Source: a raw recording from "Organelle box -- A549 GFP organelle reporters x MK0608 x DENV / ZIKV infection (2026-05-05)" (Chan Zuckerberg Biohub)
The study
Live human lung adenocarcinoma A549 cells carrying one GFP organelle marker and one mCherry virus reporter are imaged with or without dengue or Zika virus, in MK-0608 (an inhibitor of viral genome replication) or its solvent DMSO.

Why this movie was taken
It is one of 16 fields of well B3, uninfected with 30 µM MK-0608, a control arm; uninfected DMSO cells (well B2) are the comparison. Top left: GFP-SEC61B (endoplasmic reticulum). Top right: label-free phase, one plane. Bottom left: mCherry pAL40, a DENV infection sensor; from general knowledge, such sensors are ER-anchored and enter the nucleus when cut by viral protease. Bottom right: merge, GFP green, mCherry magenta. Spinning-disk confocal, 0.353 µm per pixel; 4 frames at 0, 6, 12 and 18 h after the first frame. Cells can move, divide or detach unseen between frames. GFP is a maximum projection that may not span the cells' depth. Fluorescence is shown with gamma 0.7 and fixed contrast; the brightest parts can saturate. Bleaching, drift and focus are uncorrected. Fields may overlap and are not independent replicates. The field was not chosen for what it shows and may be uneventful.

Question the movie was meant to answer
Without virus but with MK-0608, what do the cells, the ER marker and the sensor look like over 18 h, and does anything change?

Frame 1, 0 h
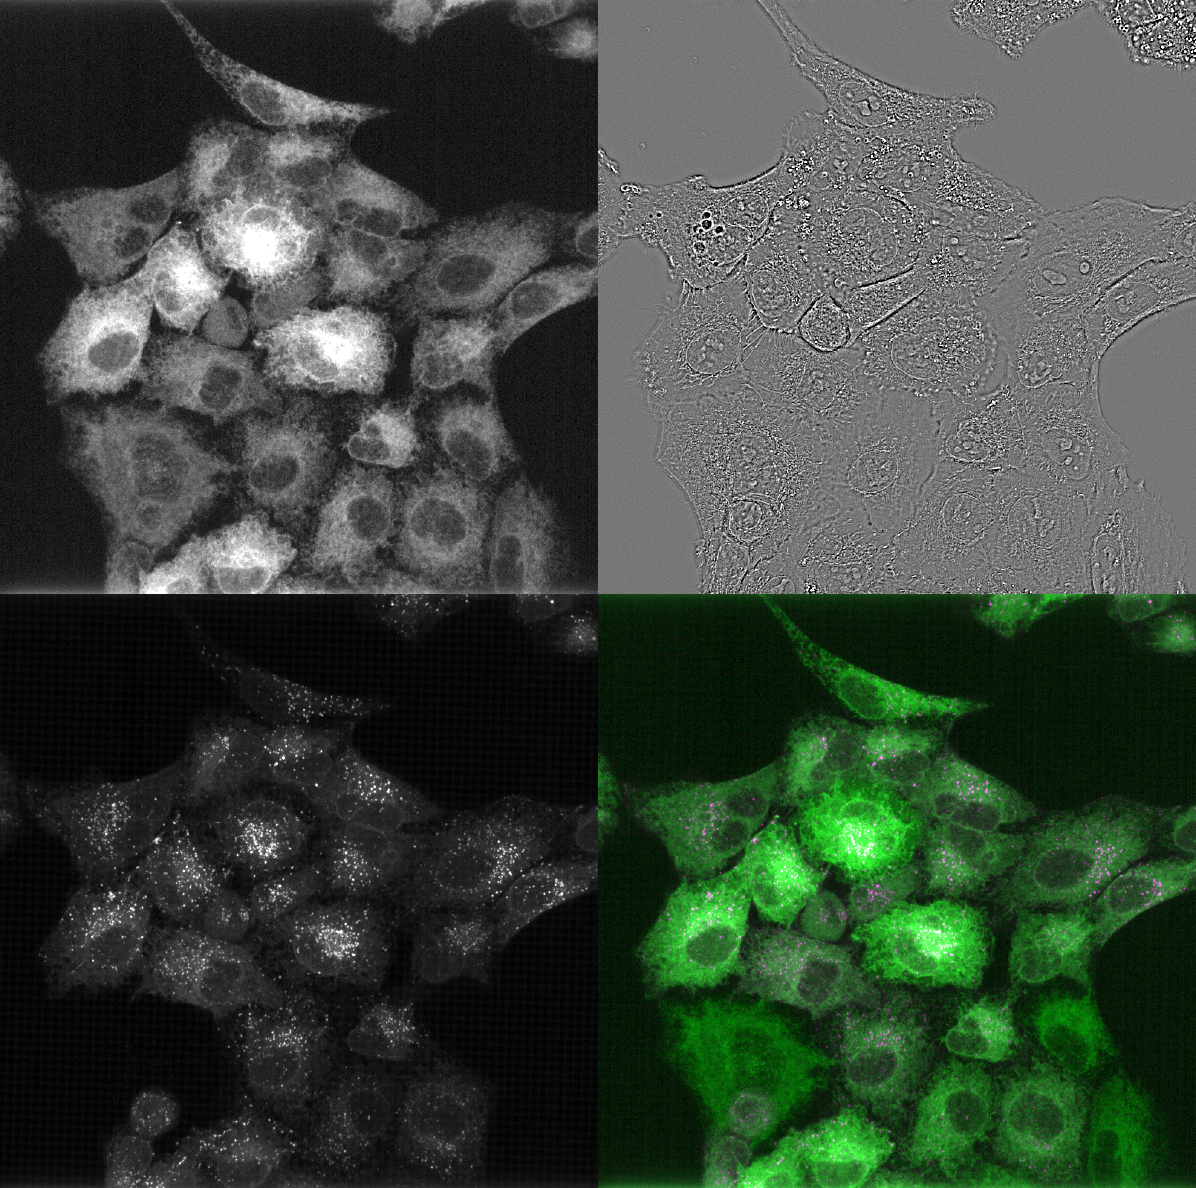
These A549 lung epithelial cells carry two ER-related probes. GFP-SEC61B, a subunit of the translocon through which new proteins enter the ER, marks the ER membrane and the nuclear envelope continuous with it. The mCherry sensor should stay anchored outside the nucleus until a dengue protease cuts it, freeing it to move in, as in a published sensor of this design (PMC9640912). MK-0608 is a nucleoside analogue that blocks viral RNA synthesis; with no virus here it has no intended target, so the field tests whether drug, expression or imaging alone alters the cells or the sensor.

At the start the cells form a spread, adherent island with visible nucleoli, covering about two thirds of the field. Their ER is dense around the nucleus and lacy toward the edges, with nuclear rims and darker nuclear interiors. SEC61B level varies widely between neighbours, as expected for uneven transgene expression. Two compact cells with strongly refractile borders sit side by side in the island's centre; they could be recent daughters or poorly spread cells.

The sensor appears as juxtanuclear puncta over a faint haze and some nuclear rims. Most nuclei are no brighter than the haze around them, consistent with uncut sensor. The puncta are probably lysosomes, where mCherry resists degradation (PMC3931630), though sensor aggregates are possible. A large cell at the island's lower left and two neighbours on its right border show almost no sensor and could not report infection. A small round body overlapping the large cell has its own border, sensor haze and puncta, so it is probably a separate rounded cell rather than a sensor-filled nucleus.

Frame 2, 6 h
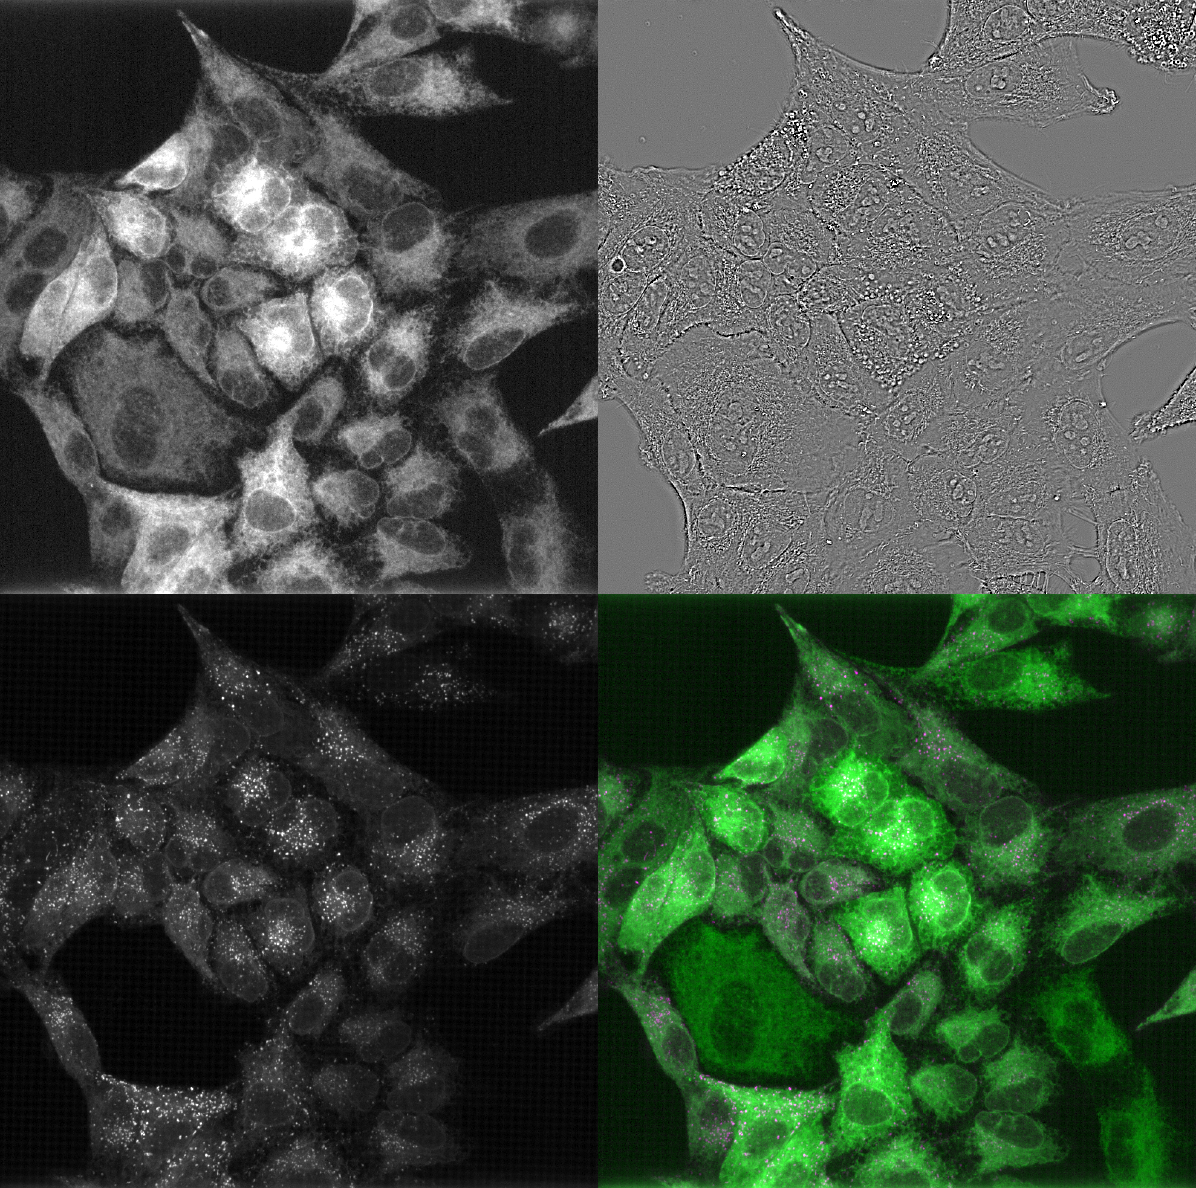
The cells keep growing and moving in MK-0608: the island is more crowded, with smaller cells in its middle and roughly ten more nuclei in the field. The spindle-shaped cell that bordered the island's top has probably crawled about 50 µm into the upper-right gap, since a cell with the same dim sensor and ruffled tip now lies there. Division probably contributed to the crowding. Where single strongly SEC61B-positive cells lay, there are now adjacent pairs of similar brightness, as expected if daughters share inherited ER and transgene expression. No mitosis was caught, though, and cells also moved in from outside the field.

The ER stays lacy with clear nuclear rims, showing no general fragmentation or collapse. Sensor remains in juxtanuclear puncta, haze and rims, with no nuclear filling, so nothing suggests protease-like cleavage. The SEC61B-bright cells just below the large sensor-poor cell now hold many large, scattered sensor puncta, where few were visible before. This probably reflects lysosomal accumulation or clustering, although some of this cytoplasm may have moved in from below the field.

The large sensor-poor cell persists, with intact ER and flat, attached cytoplasm in phase, so its sensor gap is not a hole in the island. The round sensor-bearing body no longer overlaps it, and an elongated sensor-bearing cell lies along its outer edge; this favours a separate cell that respread, though identity across six hours is uncertain.

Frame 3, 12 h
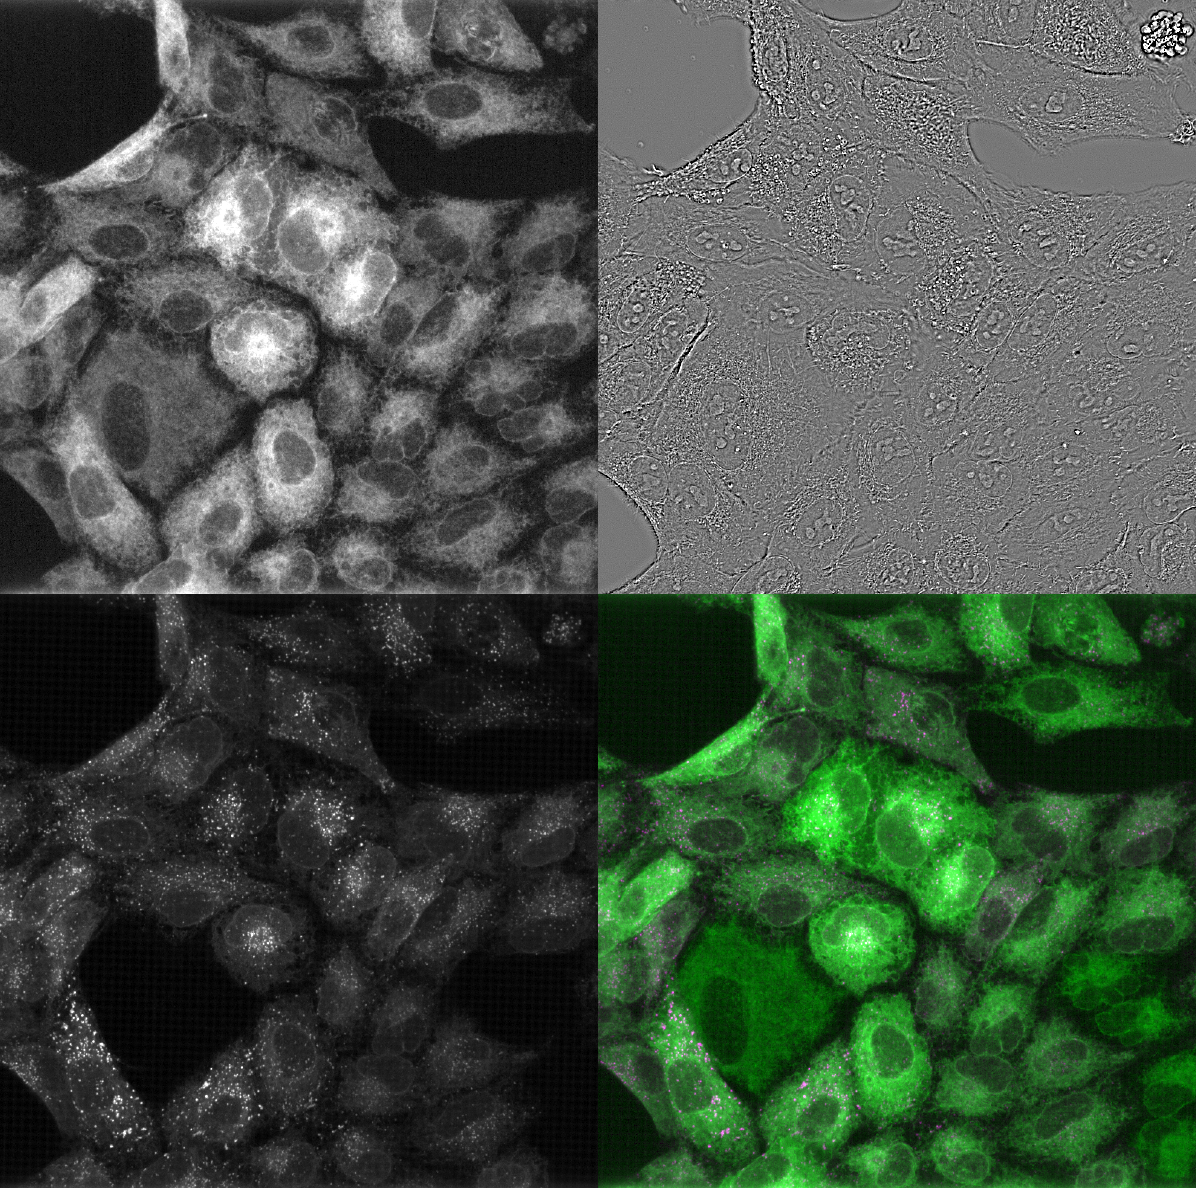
The island keeps spreading and rearranging in MK-0608, so cells now cover almost nine tenths of the field. The lower part of its right side has closed while an upper-right gap remains, and the small cells crowded above the large sensor-poor cell have given way to broader ones. The four strongest SEC61B cells probably remain four, so this group gives no sign of division. Division may have continued elsewhere: the two sensor-free cells along the right border have become about four, some with lobed nuclei, though migration from outside the field could also explain them.

One cell at the upper right edge has become a ball of blebs with weak SEC61B signal but persistent sensor puncta, probably apoptosis. It may be the granular cell seen there earlier; one death cannot be blamed on the drug.

Elsewhere the ER stays mostly lacy. In two granular cells near the upper right, ER strands cross the nuclear area, probably as nuclear-envelope folds or overlying ER; an early stage of mitosis is also possible. The large sensor puncta below the sensor-poor cell persist, now in two separate cells along its lower border, without a clear further increase. Nuclei are no brighter than the surrounding sensor haze, giving no sign of sensor cleavage.

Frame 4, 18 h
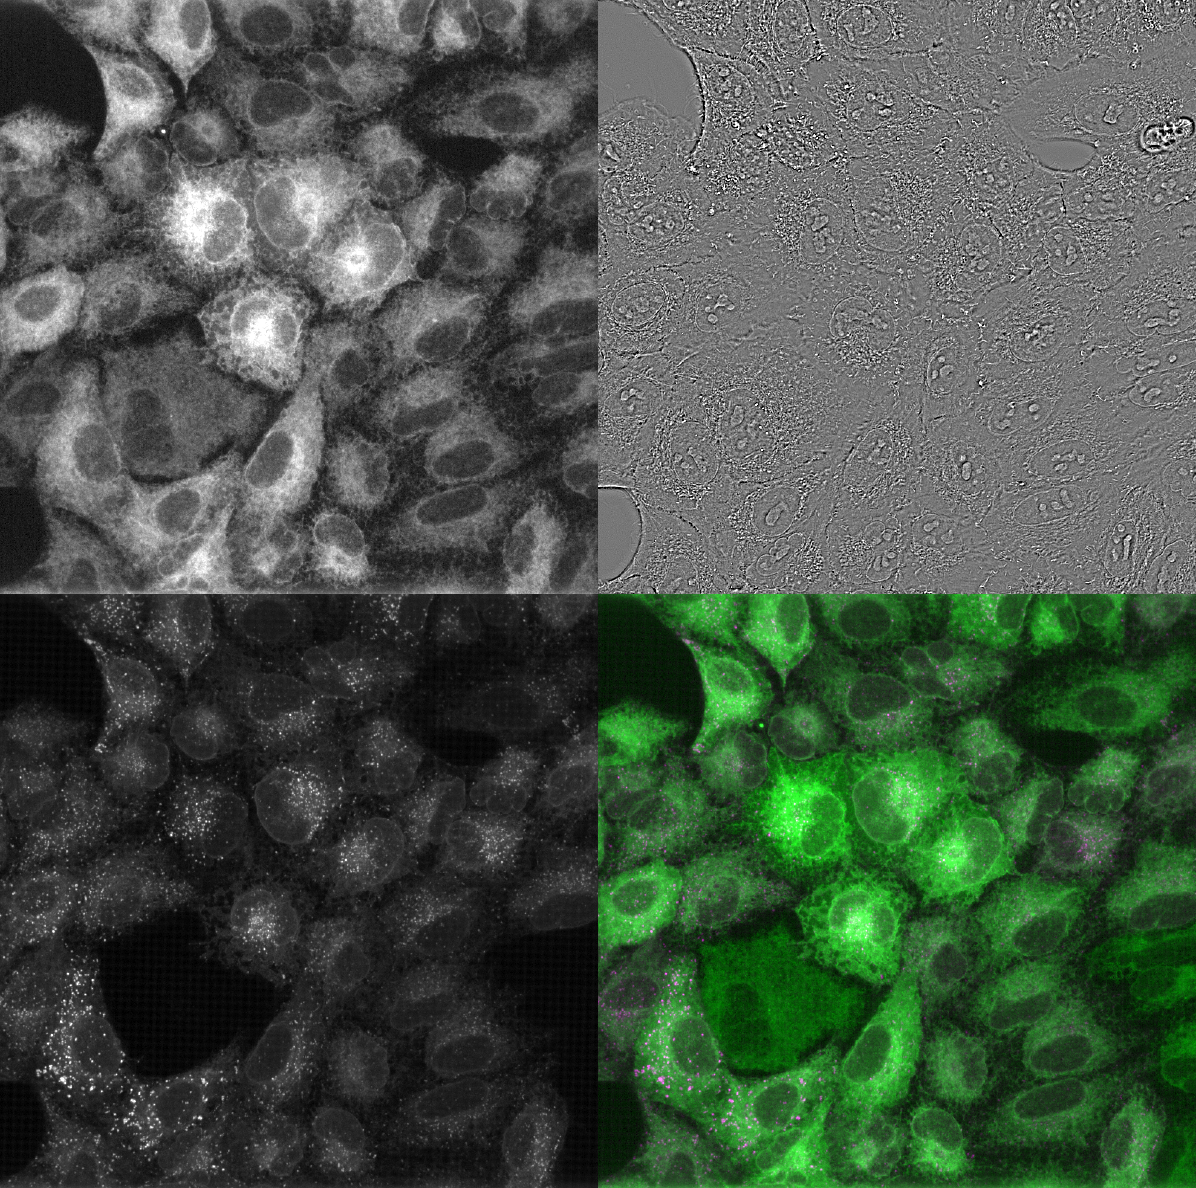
The A549 cells continue to close their sheet in MK-0608, now covering about 96% of the field. Spreading and migration have shrunk the upper-right gap from about 1,600 to a few hundred µm², with the probable spindle-cell migrant, still dim in sensor, lying along it. The stretched cells bordering the upper-left gap have shortened and broadened. The four strongest SEC61B cells still number four. They show no visible division, and their ER remains dense beside the nucleus and reticular toward the edges. Sensor puncta in these cells cluster in the same juxtanuclear zone, probably lysosomes gathered near the centrosome.

The large sensor-poor cell persists between neighbours, as does the sensor-free group on the right. Cells along the large cell's lower border retain large, bright puncta, so this sensor accumulation is sustained but local. Several nuclei are lobed, as some were earlier, which could reflect past faulty divisions.

The blebbed cell is gone, having probably detached or drifted; a compact refractile body near the right edge may be a remnant. Nuclei still show no sensor filling. Over 18 h, uninfected cells remain largely healthy, but excluding a subtle drug effect needs the DMSO wells.

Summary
A549 lung epithelial cells carry SEC61B in their ER and nuclear envelope, plus a sensor expected to stay anchored outside the nucleus until dengue protease cuts it. At 0 h the cells form a loose island with dense perinuclear ER, lacier peripheral ER and sensor puncta beside the nuclei. By 6 h the island is more crowded, and pairs of similar SEC61B brightness suggest division, though no mitosis was clearly caught. Cells spread and migrate throughout, raising cover from about 66% of the field at 0 h to 77, 88 and 96% at 6, 12 and 18 h. The four strongest SEC61B cells stay four at 12 and 18 h, so they show no further division. One cell at the upper right becomes a ball of blebs at 12 h, probably apoptotic, and is gone or displaced by 18 h. Throughout, the ER remains reticular with clear nuclear rims. The sensor stays in puncta, faint haze and rims, with no nuclear filling, as expected without viral protease.

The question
The movie answers partly. In uninfected cells with MK-0608, all four frames show mostly attached cells, continuous ER networks and no sensor filling of nuclei. What changes is cell density and arrangement: crowding rises most between 0 and 6 h, and the sheet closes steadily until 18 h. Large sensor puncta appear in a few cells by 6 h and persist, without nuclear entry. Mean SEC61B signal over cell area stays level and mean sensor signal rises only about 14%, so neither probe shows a general collapse. The one probable death, at 12 h, cannot be assigned to the drug.

Three DMSO fields look alike: their cells also spread (from 53-56% to 73-86% cover), keep a reticular ER, bear sensor puncta without nuclear filling and include lobed nuclei. Another MK-0608 field of this well shows probable metaphase cells at 12 and 18 h, so the drug does not stop entry into mitosis. A subtle effect on growth, ER or sensor turnover cannot be excluded: starting densities differ, there is one well per condition, the time of drug addition is not given, and six-hour gaps hide divisions.

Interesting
1. Cells below and left of the large sensor-poor cell contain unusually large, bright sensor puncta from 6 h to 18 h. Lysosomal mCherry accumulation is likely, since mCherry persists in lysosomes (PMC3931630); aggregation is possible (moderate confidence). A DMSO field has cells with similar large puncta, so the drug need not cause them. LysoTracker or LAMP1 staining would test their identity.

2. The large cell keeps SEC61B but almost no sensor at every time point, and a sensor-free group on the right grows from two cells to about four by 12 h; none could report infection. A clone that silenced or lost the sensor transgene is plausible (absence certain, cause unknown). Sensor DNA and RNA measurements in sorted sensor-negative cells, and viral antigen staining in infected wells, would show the cause and how many infections are missed.

3. Lobed or multiple nuclei occur from 0 h onward, and also in DMSO fields, so they need not come from the drug. They could reflect faulty divisions, common in cancer lines (shape fairly certain, cause low confidence). Blinded nuclear counts across MK-0608 and DMSO wells, with a DNA label and frequent imaging, would show whether the frequency differs.

